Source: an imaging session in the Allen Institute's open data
# A resting visual cortex that rebounds between the pictures

A mouse sat in front of a screen on which the same striped pattern came and went every 0.7 seconds. While it rested, two thirds of the active neurons recorded in its visual cortex were more active at the end of the blank gap than late in the pattern. They came on together about 90 ms before each pattern was due. If the pattern failed to arrive, many kept climbing. If it arrived early, a largely different, small group responded strongly.

This looks like a circuit that predicts when things will happen. Yet all three behaviours also appeared when the timing was random, and all three faded when the mouse ran. Most of the apparent foresight is the aftermath of the previous stimulus, unfolding on a fixed schedule in a resting brain. The climb was larger under regular timing, but recent stimulation and time in the session could explain that without any expectation.

## The circuit and the experiment

Primary visual cortex (V1) receives the eye's signals through the thalamus. The neighbouring lateromedial area (LM) is one of its main targets and sends signals back. Theories of predictive processing propose that such circuits learn regularities and flag departures from them. This session of the Allen Institute's OpenScope project asks whether that holds for timing.

The animal was a five-month-old male, head-fixed on a disc, free to run and given no task. Excitatory and inhibitory neurons alike carried the calcium indicator jGCaMP8s, targeted to cell bodies. Four depths in each area, from about 60 to 400 µm, were imaged 10.7 times a second. Of 1,369 cell bodies, 697 gave clear, distinct signals: 352 in V1 and 345 in LM, mostly near 200 and 300 µm. Large calcium transients halved in under 0.2 s, fast enough to tell a stimulus from the gap after it. Activity is given in SD, the standard deviation of each cell's own signal over the session.

In the 27-minute regular block, one drifting grating appeared 2,239 times, lasting 367 ms and separated by 334 ms of grey. On 35 occasions each, the gap was shortened to 133 ms, lengthened to 484 ms or to 1 s, or a grating was left out. Blocks of 14 mixed directions, with the same rhythm, came before and after. Next came a rapid stream of back-to-back gratings, and then a random block that showed the repeated grating with gaps from 133 ms to 1.5 s. All these blocks included occasional omissions. The mouse was still for about three quarters of the regular block and ran through roughly half of the random one.

## Rest and running put the population in opposite phases

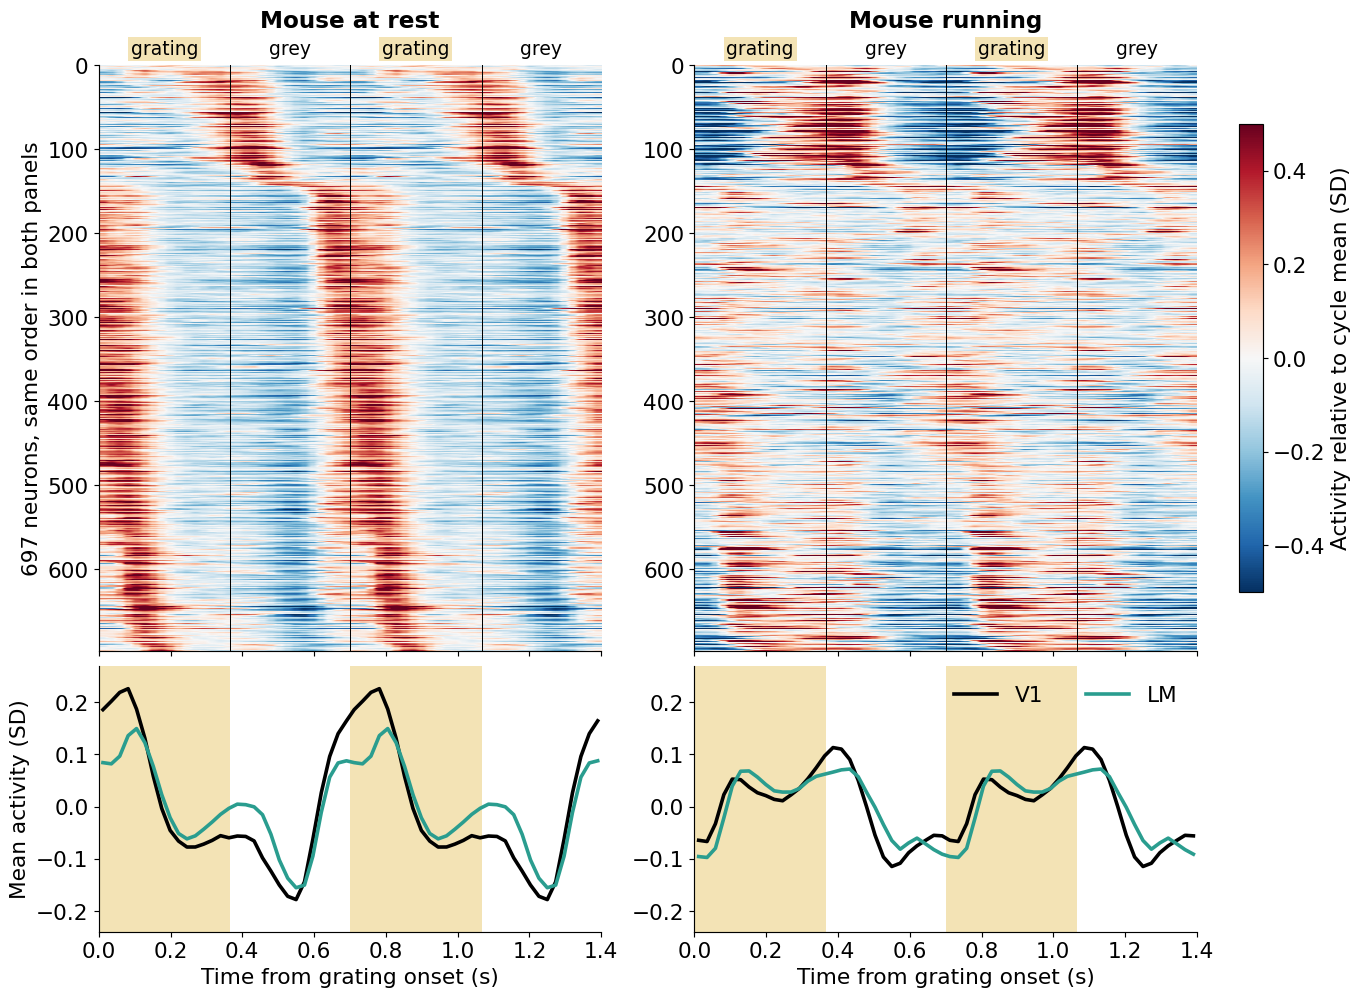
Each row above is one neuron, with its average cycle drawn twice. At rest, 471 neurons (68%) were reliably more active at the end of the grey gap than late in the grating. Only 120 (17%) showed the reverse. The grey-preferring cells rose late in the gap and peaked just as the next grating's signal reached cortex, within 0.1 s of its onset. Then they fell away while the grating was still on the screen. The gap also held the cycle's quietest moment, so whole gap and whole grating differed little on average. The cells' roles were stable: 97% of those with a preference in the first third of the block leaned the same way in the last third.

Running reversed the balance. Now 18% preferred grey and 38% preferred the grating. With equal amounts of data, the resting figures were 55% and 13%, so the reversal does not come from having fewer running trials. The grey-preferring cells lost their preference, from 0.32 SD to zero on average, while the grating-preferring cells nearly doubled theirs, from 0.30 to 0.57 SD. Strong arousal without running went part of the way. In the 5% of resting cycles with the widest pupil, the population's bias toward grey was halved.

The grey preference belongs to the cells and not to the glow of surrounding tissue: it was present in 76% with no correction for that background and 62% with full subtraction. It did depend on the stimulus. With mixed directions, only a third of cells preferred grey, although they still outnumbered grating-preferring cells about two to one. A likely reason is that any one grating excites a minority of neurons and, through shared inhibition, holds down the rest. Running appears to strengthen the excitation and remove the surge that follows release.

## The apparent anticipation is a rebound

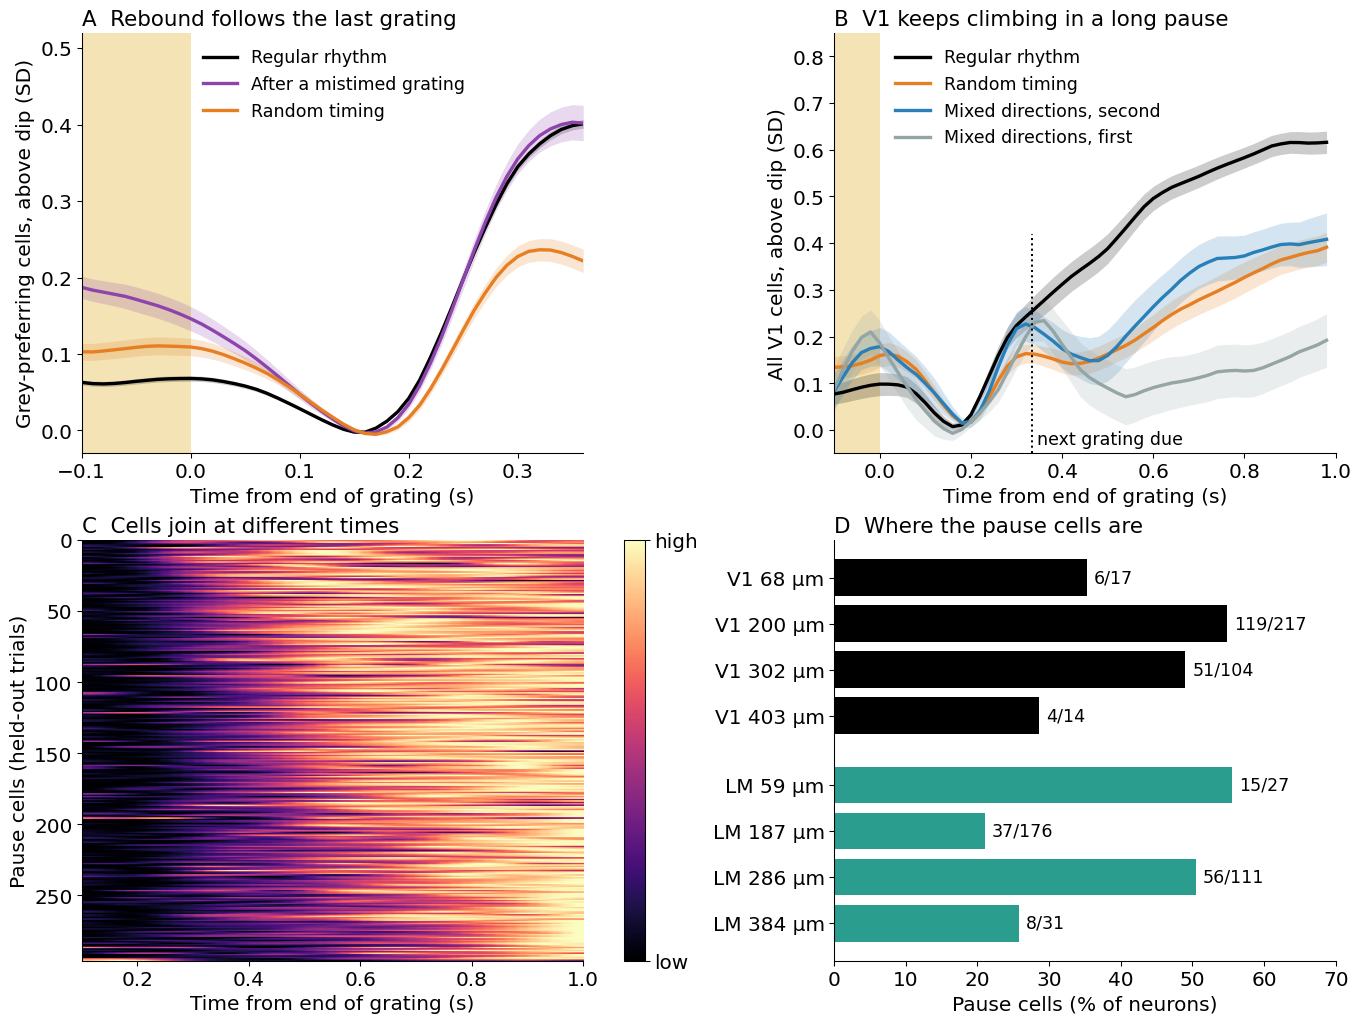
After each grating ended, the grey-preferring cells dipped to a minimum at about 155 ms and then rose sharply, fastest at about 245 ms (panel A; bands are standard errors). Because the next grating was due at 334 ms, the rise seems to announce it.

The cells were in fact timing from the previous grating. After an early or late grating, they rebounded 235 to 255 ms after that grating's end, keeping nothing of the old beat. In the random block they rebounded at 245 ms again. In the opening block of the session they already did so at 255 ms. The clock starts at the grating's end and not its onset: in the rapid stream, where gratings were 100 ms shorter, the rebound still came about 270 ms into a blank. Context affected the size of the rebound, 0.36 SD in the regular block against 0.24 SD in the random one, but hardly its timing. Running shrank it to about 0.08 SD.

The rebound was a shared event. It appeared on 97% of resting cycles, with the same timing in V1 and LM. Its size varied from cycle to cycle in step across the two areas (correlation 0.60), although they fluctuated together about as closely at other points in the cycle.

Other work describes 3 to 5 Hz rhythms in mouse V1 that visual stimuli can trigger, especially familiar ones (Gao and colleagues, 2021), and ties such rhythms to the loop between thalamus and cortex (Nestvogel and McCormick, 2022). A dip and recovery lasting a quarter of a second would fit one cycle of such a rhythm: the grating's disappearance evokes inhibition, and the loop springs back. This is an inference, since the thalamus was not recorded. The fit is also imperfect, because those rhythms have been reported in moving mice too.

## In a long pause, ordinary tuned neurons keep climbing

When grey lasted a full second, the rebound ran on into a slower climb (panel B). Late in the pause, 296 neurons (42%) were above their average level in the preceding cycle and 151 (22%) were below it. Stretches of normal rhythm, treated as if they were pauses, produced no rising cells. The pupil and running speed did not change detectably after a pause.

These pause cells joined at different moments (panel C). The earliest tenth were halfway up by 0.31 s after the grating ended, the typical cell by 0.49 s, and the latest tenth only after 0.69 s. Their order was moderately repeatable across separate trials (correlation 0.56). The population held a usable record of elapsed time. Its activity in a single imaging frame gave the time since the last grating with a median error of 70 ms, against 171 ms for guessing. This was no fixed clock, however. In the random block the same readout still advanced with time but ran about 160 ms behind.

Ramping through an omitted image is best known in VIP interneurons, a small inhibitory class, and was weak in excitatory cells in the study by Garrett and colleagues (2020). Here 55% of active V1 neurons at 200 µm did it. That is far too many to be VIP cells alone, so most are probably excitatory, although the indicator does not reveal cell type.

Nor were they specialists for absence. Of the pause cells, 72% were tuned for grating direction, mostly to gratings other than the repeated one. Only 21% of those tuned cells preferred an orientation within 22.5° of it, compared with 62% of tuned cells that fell during the pause. The simplest reading is that the repeated grating drives its own cells and suppresses others, which recover at different rates once it stops. Electrical recordings have likewise found cortical firing that ramps through an omission with no break at the expected moment (Nitzan and Buzsáki, 2025).

## The climb is largest in the regular block, but need not signal surprise

The size of the climb depended on more than the last grating. In the resting mouse, V1 climbed 0.59 SD above its dip during pauses in the regular block (95% interval 0.55 to 0.63). After the same grating and the same length of grey in the random block, it climbed 0.34 SD (0.28 to 0.40). Largely the same cells took part, since 95% of pause cells rose in both. LM showed a smaller difference, 0.31 against 0.22 SD.

Gratings came more densely in the regular block and the pupil was smaller. Allowing for both left a V1 difference of about 0.15 SD. But the climb, already strong in the first minute, also shrank through the regular block, from 0.64 SD in the first third to 0.52 SD in the last. The random block came later still. Allowing for that decline left no detectable difference between the blocks, with an uncertainty of about 0.2 SD.

Other observations also count against a signal of violated expectation. V1's rebound was already nearly twice as large in the regular block before any grating was overdue. Omissions in the two mixed-direction blocks broke the same rhythm, yet gave climbs of only 0.15 and 0.39 SD, no clear gain over random timing. And in the few regular-block pauses during running the climb was 0.21 SD, though the rhythm was just as predictable.

Accumulating effects of dense, identical stimulation could produce the extra climb, although this session cannot exclude expectation. Huang and colleagues (2026), using longer intervals in medial visual and parietal cortex, found nearly identical ramps in fixed and jittered sequences. They too read ramping as recovery from the last stimulus that happens to encode elapsed time.

## An early grating recruits a largely separate group of cells

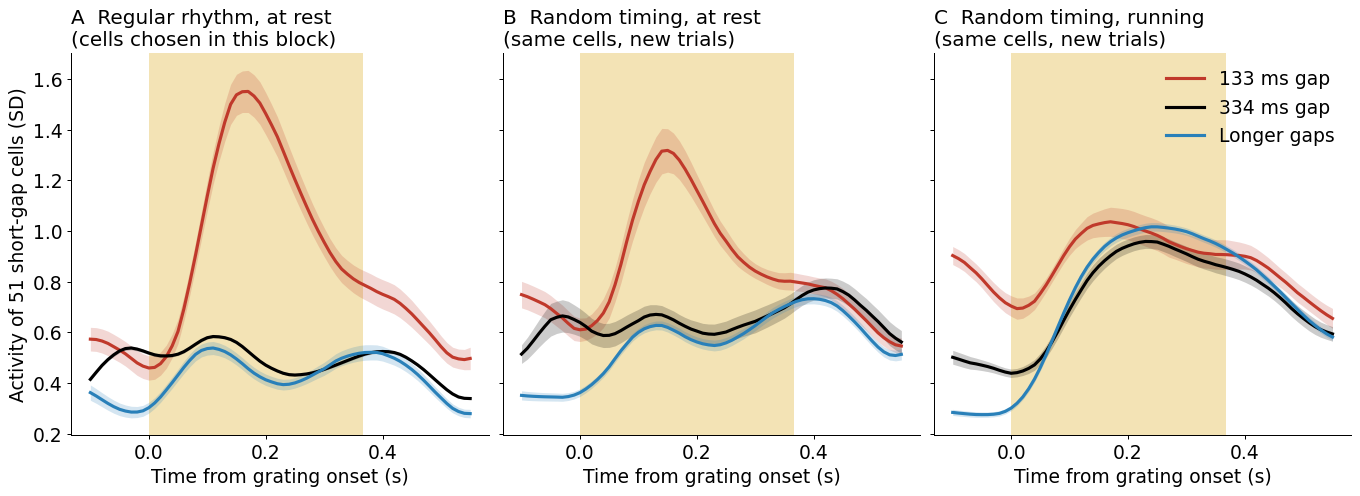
A grating that follows its twin after only 133 ms might be expected to find the circuit fatigued. Some cells did respond less (28 of them), but 51 neurons, 7% of the population, responded much more, peaking about 150 ms after onset. A few dozen others gained more weakly. Few of the short-gap cells were also pause cells, and about two thirds fell during pauses. Largely different neurons thus marked "too soon" and "too late".

The short-gap cells needed no broken rhythm. On resting trials not used to pick them, their extra response was 0.75 SD in the regular block (interval 0.61 to 0.88), where a short gap occurred 1.5% of the time. It was 0.57 SD (0.43 to 0.71) in the random block, where it was one common gap among seven, and 48 of the 51 cells showed it there. Across all neurons, the advantage of the short gap over the usual gap was nearly the same in the two blocks, 0.13 and 0.12 SD. Most of the effect therefore owes nothing to surprise.

The effect was confined to the shortest interval. In the random block these cells reached 1.17 SD after the 133 ms gap and between 0.53 and 0.63 SD after every other gap. Their peak fell about 280 ms after the previous grating ended, just when the population rebounds. Adding their separate rebound and onset responses predicts a rise of 0.50 SD above baseline. They rose by 0.86 SD, although the indicator itself may exaggerate bursts.

A plausible mechanism is coincidence: the new input arrives as inhibition lifts, and the two together push cells past threshold. Running does not settle this. It nearly abolished the rebound and cut the short gap's advantage to 0.11 SD, but mainly because the cells now responded well after every gap (panel C). There is also a rival explanation. With the short gap, successive gratings began exactly one drift cycle apart, so the stripes may have seemed to continue their motion.

## LM near 190 µm has fewer pause cells and more short-gap cells

The two kinds of cell were unevenly distributed. Pause cells made up 55% of V1 neurons at 200 µm, 49% at 302 µm and 50% of LM neurons at 286 µm (panel D of the rebound figure; the other depths held few usable cells). In LM at 187 µm they were only 21%, and were outnumbered by cells that fell during the pause (36%). The shortfall held among cells of equal signal quality.

That same LM population contained 25 of the 51 short-gap cells, 14% of its neurons against 5% everywhere else. It also shared the quick rebound, with 68% of its cells preferring grey. So a population can have the rebound and largely lack the slow climb, which suggests that the two have different causes.

This part of LM does not seem just to copy V1. One guess is that its local inhibition passes abrupt, synchronous input and cancels slowly rising input. Each depth was sampled by a single field of view, however, so the difference could belong to this patch of cortex and not to a layer.

## Repetition damped the response but left no lasting fatigue

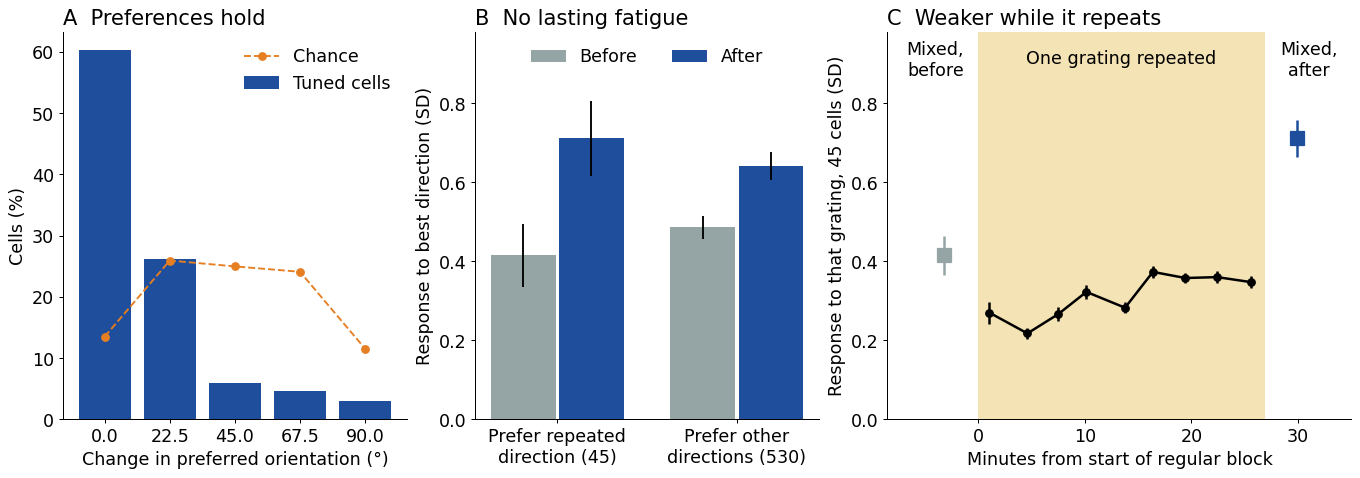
Of the neurons tuned for direction before the regular block, 86% kept their preferred orientation to within 22.5° afterwards, against 39% by chance (panel A). The 45 cells that preferred the repeated direction showed no lasting fatigue. Their resting response to it among mixed directions rose from 0.41 SD before the block to 0.71 SD after (panel B).

While the grating was repeating, however, they responded a little over half as strongly as they did among mixed directions, even at matched pupil size (panel C). This resembles stimulus-specific adaptation, in which a frequent stimulus loses its effect, perhaps through weakened synapses or recruited inhibition. The damping did not deepen over two thousand repeats: the response was 0.24 SD in the first third of the block and 0.36 SD in the last. It seems to build over more than one presentation, since a single preceding grating of a cell's preferred orientation left its next response roughly intact.

The growth across the session is weak evidence for learning about that particular grating. Cells preferring other directions also strengthened, from 0.49 to 0.64 SD, and the difference between the groups was not reliable. Gaze shifted between the two measurements, which could account for up to a quarter of the overall gain, and the focus drifted by up to 6 µm. A general increase in responsiveness is the cautious reading.

## What this suggests about the circuit

In this one resting mouse, the end of a stimulus started a sequence in visual cortex: a dip at about 150 ms, a rebound across both areas at about 250 ms, and a staggered climb over the rest of the second. The next stimulus met a different circuit depending on when it came. An early one coincided with the rebound and drove the short-gap cells. A punctual one cut the climb short. A late one let it grow large.

Such a circuit distinguishes early, punctual and late events without having to know the rhythm. The size of the rebound and climb varied with running and from block to block, but nothing here requires expectation. Because the usual gap happened to end just after the rebound, the schedule resembled prediction. If this account is right, a mouse accustomed to a much longer gap should still rebound a quarter of a second after each grating, long before the next is due.

